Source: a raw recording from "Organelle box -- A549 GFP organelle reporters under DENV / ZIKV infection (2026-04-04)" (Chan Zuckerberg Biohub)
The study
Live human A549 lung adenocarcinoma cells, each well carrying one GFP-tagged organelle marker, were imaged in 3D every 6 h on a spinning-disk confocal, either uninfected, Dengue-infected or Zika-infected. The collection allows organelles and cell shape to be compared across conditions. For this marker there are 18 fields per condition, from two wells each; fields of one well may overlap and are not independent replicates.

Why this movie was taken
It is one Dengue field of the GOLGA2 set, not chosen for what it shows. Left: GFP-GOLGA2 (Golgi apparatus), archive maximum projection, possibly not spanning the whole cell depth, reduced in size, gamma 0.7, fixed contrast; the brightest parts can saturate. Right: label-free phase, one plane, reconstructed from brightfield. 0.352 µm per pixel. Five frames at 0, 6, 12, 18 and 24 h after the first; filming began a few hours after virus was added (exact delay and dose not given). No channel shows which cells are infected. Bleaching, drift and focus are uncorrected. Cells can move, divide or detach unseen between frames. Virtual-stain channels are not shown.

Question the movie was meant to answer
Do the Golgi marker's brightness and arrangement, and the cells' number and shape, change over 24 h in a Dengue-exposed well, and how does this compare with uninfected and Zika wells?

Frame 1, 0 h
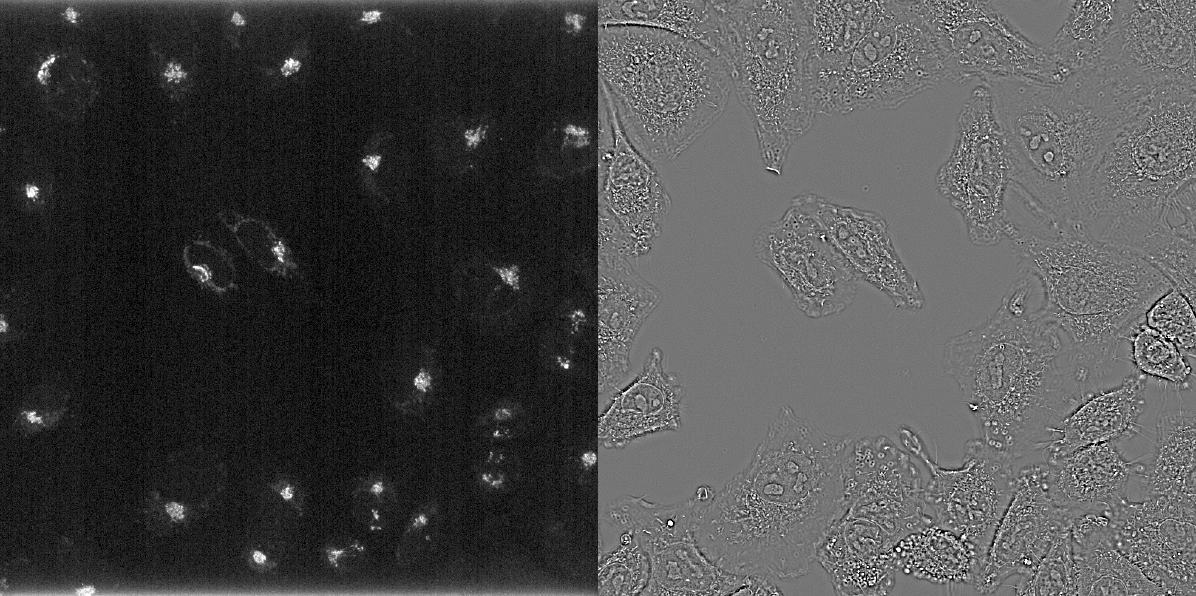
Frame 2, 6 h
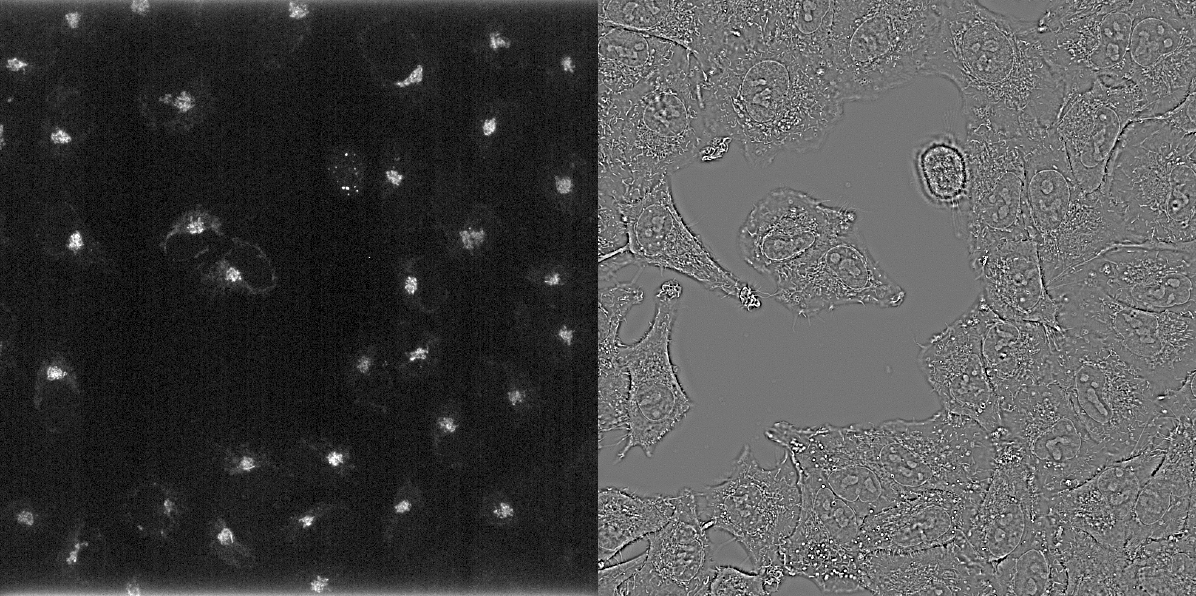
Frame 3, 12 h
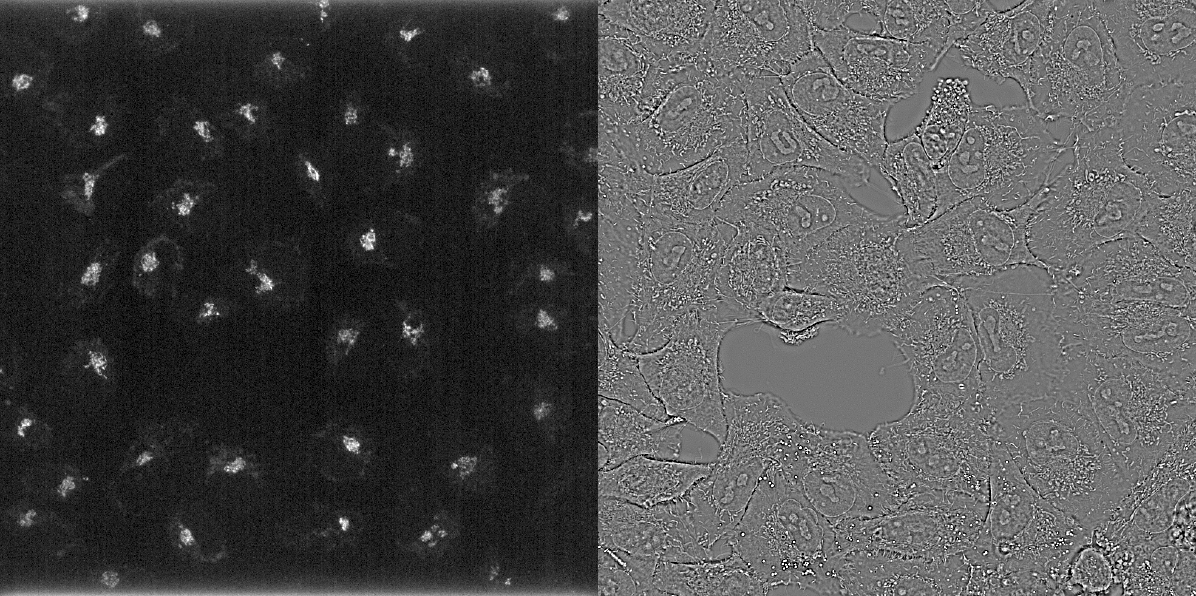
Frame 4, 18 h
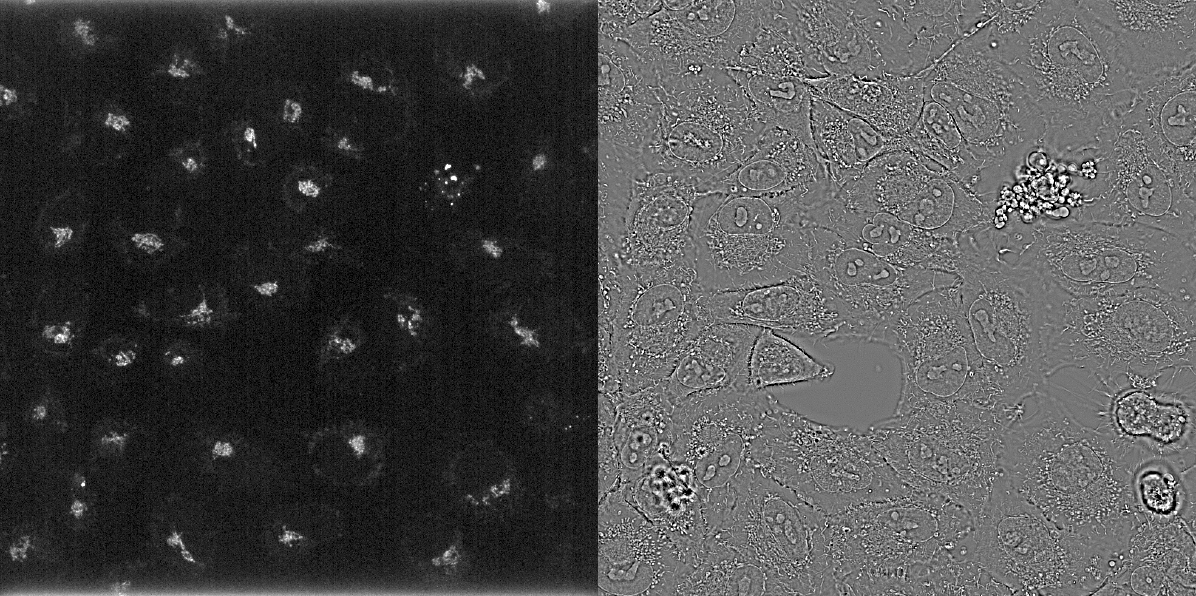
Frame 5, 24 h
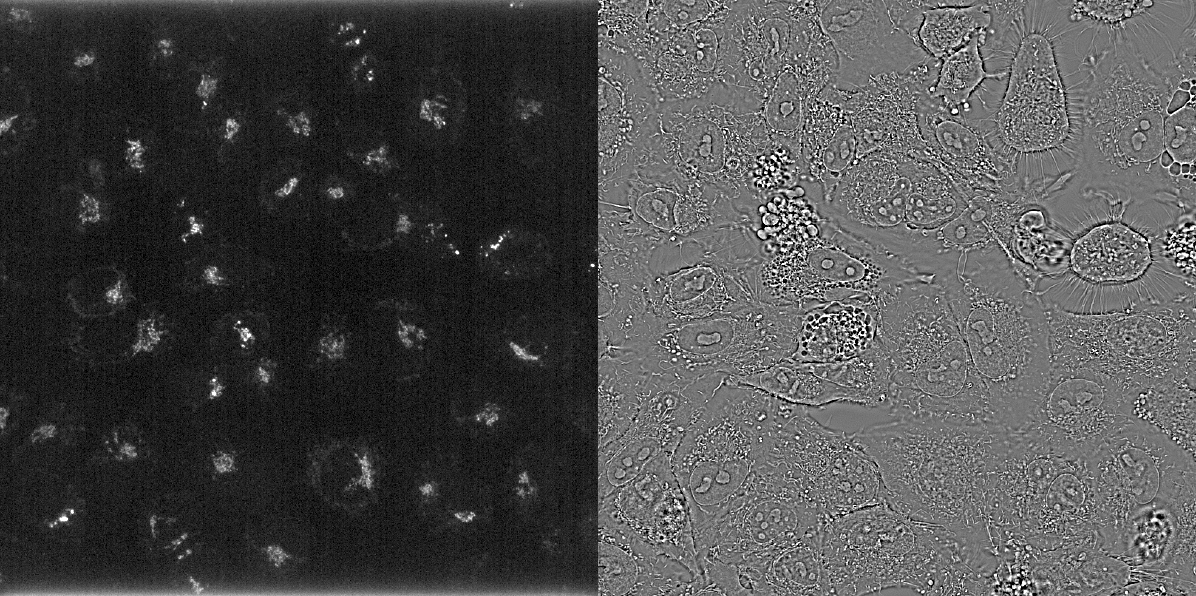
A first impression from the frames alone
Golgi ribbons loosen in visibly intact cells before most cells show damage. Frames: clusters that are dense and single at 6 h become wider, mesh-like or split by 18 h, when only one or two cells are blebbed. Visible injury becomes common only at 24 h. My notes record looser Golgi in other Dengue fields and a Zika field, and mostly compact Golgi in uninfected fields. Established: GM130 supports ribbon linking, and flavivirus infection has been reported to disperse GM130. Inference: ribbon unlinking may be an early response to infection rather than a product of death. Infection is unmarked, and cells cannot be followed between frames.

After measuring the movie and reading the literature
Golgi loosens before dengue-exposed cells look damaged
In three dengue-exposed fields, 31 of 82 lung cancer cells that still looked intact 12 hours into filming, and 35 of 70 at 18 hours, had a Golgi opened into a mesh or several pieces, against 9 of 64 and 12 of 80 in three uninfected fields.

No test here shows which cells are infected, whether caspases are active, or whether Golgi ribbons are truly unlinked. What can be tested is whether the Golgi loosens, where, and before what.

The Golgi of a healthy A549 cell is a tight clump by the nucleus. In the main dengue movie the share of its outline filled by bright signal fell from 0.85 at 6 h to 0.78, 0.61 and 0.56 at 12, 18 and 24 h, and cells with three or more pieces rose from 11% to 53%. Bright area stayed constant while the outline grew, so material spreads. Three further infected fields follow this course; three uninfected fields do not.

Counting only cells that look intact in phase and lie away from damage, 8 of 81 were loose in dengue fields at 6 h, 31 of 82 at 12 h and 35 of 70 at 18 h, against 7 of 57, 9 of 64 and 12 of 80 in uninfected fields. More than 40 µm from damage, the 12 h counts are 19 of 47 and 4 of 46; with crowding matched they are 23 of 61 and 7 of 41. Damaged area in the main field at 12 h, 0.4%, is within the control range. Dimming, blur, threshold and saturation do not produce the effect.

Some results weaken it. By median the main movie at 12 h is no looser than at 0 h; the large step is 12-18 h, when damage also begins, and the second dengue well already had some damage at 12 h. Half the intact dengue cells stay compact at 18 h. Zika is unclear at 12 h (7 of 23). One uninfected field began with 5 of 11 loose, and two ended near 0.3 of all cells. So the ordering is a population statement resting mainly on 12 h, from two dengue and two uninfected wells. One Zika cell was followed from compact to punctate to blebbed. The projection may clip or flatten a Golgi; signal loss was no greater in infected fields, but the stacks were not available.

An effect of infection is most likely; a hidden early death stage or bystander response remains possible. The record has no paper. GM130 dispersal in fixed dengue- and Zika-infected cells at 48 h is published (PMC8648732). This adds a milder, earlier form in live human lung cells, ordered against visible damage: a new case of a known kind. All 18 fields per condition, with antigen and caspase reporters, would decide it.

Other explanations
1. Earliest, phase-invisible stage of death, about 20-25%. For: weak link with nearness to damage in DENV at 18 and 24 h (rho 0.27, 0.31) and the one Zika cell that later blebbed. Against: 19/47 loose >40 µm from damage at 12 h; no such gradient in DENV at 12 h (rho -0.16), and uninfected cells show one at 12 h too (rho 0.30), so it is not specific. Not excluded without caspase.
2. Bystander response (interferon, factors from dying neighbours), about 10%. Untested.
3. Crowding: rejected by neighbour-distance matching.
4. Dimming or bleaching: rejected; halving signal with added noise leaves solidity unchanged.
5. Focus: blur raises solidity, the wrong direction.
6. Saturation: effect remains without Golgi holding near-saturated pixels.
7. Projection not spanning the cell: clipping could split a Golgi. Signal per Golgi at 24 h relative to 6 h is 0.69-0.85 in DENV and 0.62-0.95 in uninfected, so no extra loss is seen, but the stacks are not available and this is unlikely rather than excluded. Flattening in projection alone is also not excluded.
8. Mitosis: scattered Golgi in rounded cells in all conditions; partly filtered, too few to explain it.
9. Well position: infected and uninfected agree at 6 h (8/81 vs 7/57), but wells are few.

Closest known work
PMC8648732 (opened), the nearest: fixed Vero, BHK-21 and C6/36 cells with DENV or ZIKV (MOI 3) show GM130 change from a juxtanuclear mark to a fuzzy, dispersed pattern at 48 hpi; DENV NS1 alone does this, NS3 does not; GOLGA2 mRNA rises at 24 hpi in BHK-21. Same: viruses, marker, direction. Differs: fixed single endpoint, other cells, GM130 images not quantified, full dispersion, no relation to cell damage. Left as new: live A549 cells, partial loosening, timing and its order against visible damage.
PMC7381349 (opened at passages): ZIKV effects on PML bodies, mitochondria and lipid droplets; no Golgi result in passages read.
PMC8435300 (abstract only): ZIKV glioblastoma EM, Golgi barely visible.
PMC7925091 (abstract only): HCV fragments the Golgi via IRGM, NLRP3, ASC.
PMC11627363 (abstract only): H5 influenza swells and fragments the Golgi in A549.

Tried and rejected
First segmentation gave no output (probably too slow); rewritten. Dimming, blur, threshold, linking distance, saturation, peak and crowding matching, and loose-cut changes did not remove the effect. The gradient with distance from damage is weak and not virus-specific. Tracking across 6 h worked for one Zika cell only. Overlap between the two B2 fields: phase NCC at most 0.09 against 1.0 for a control crop, so no convincing overlap. My crop scoring was coded but I had already seen the movies. The full 18-field sets could not be opened.

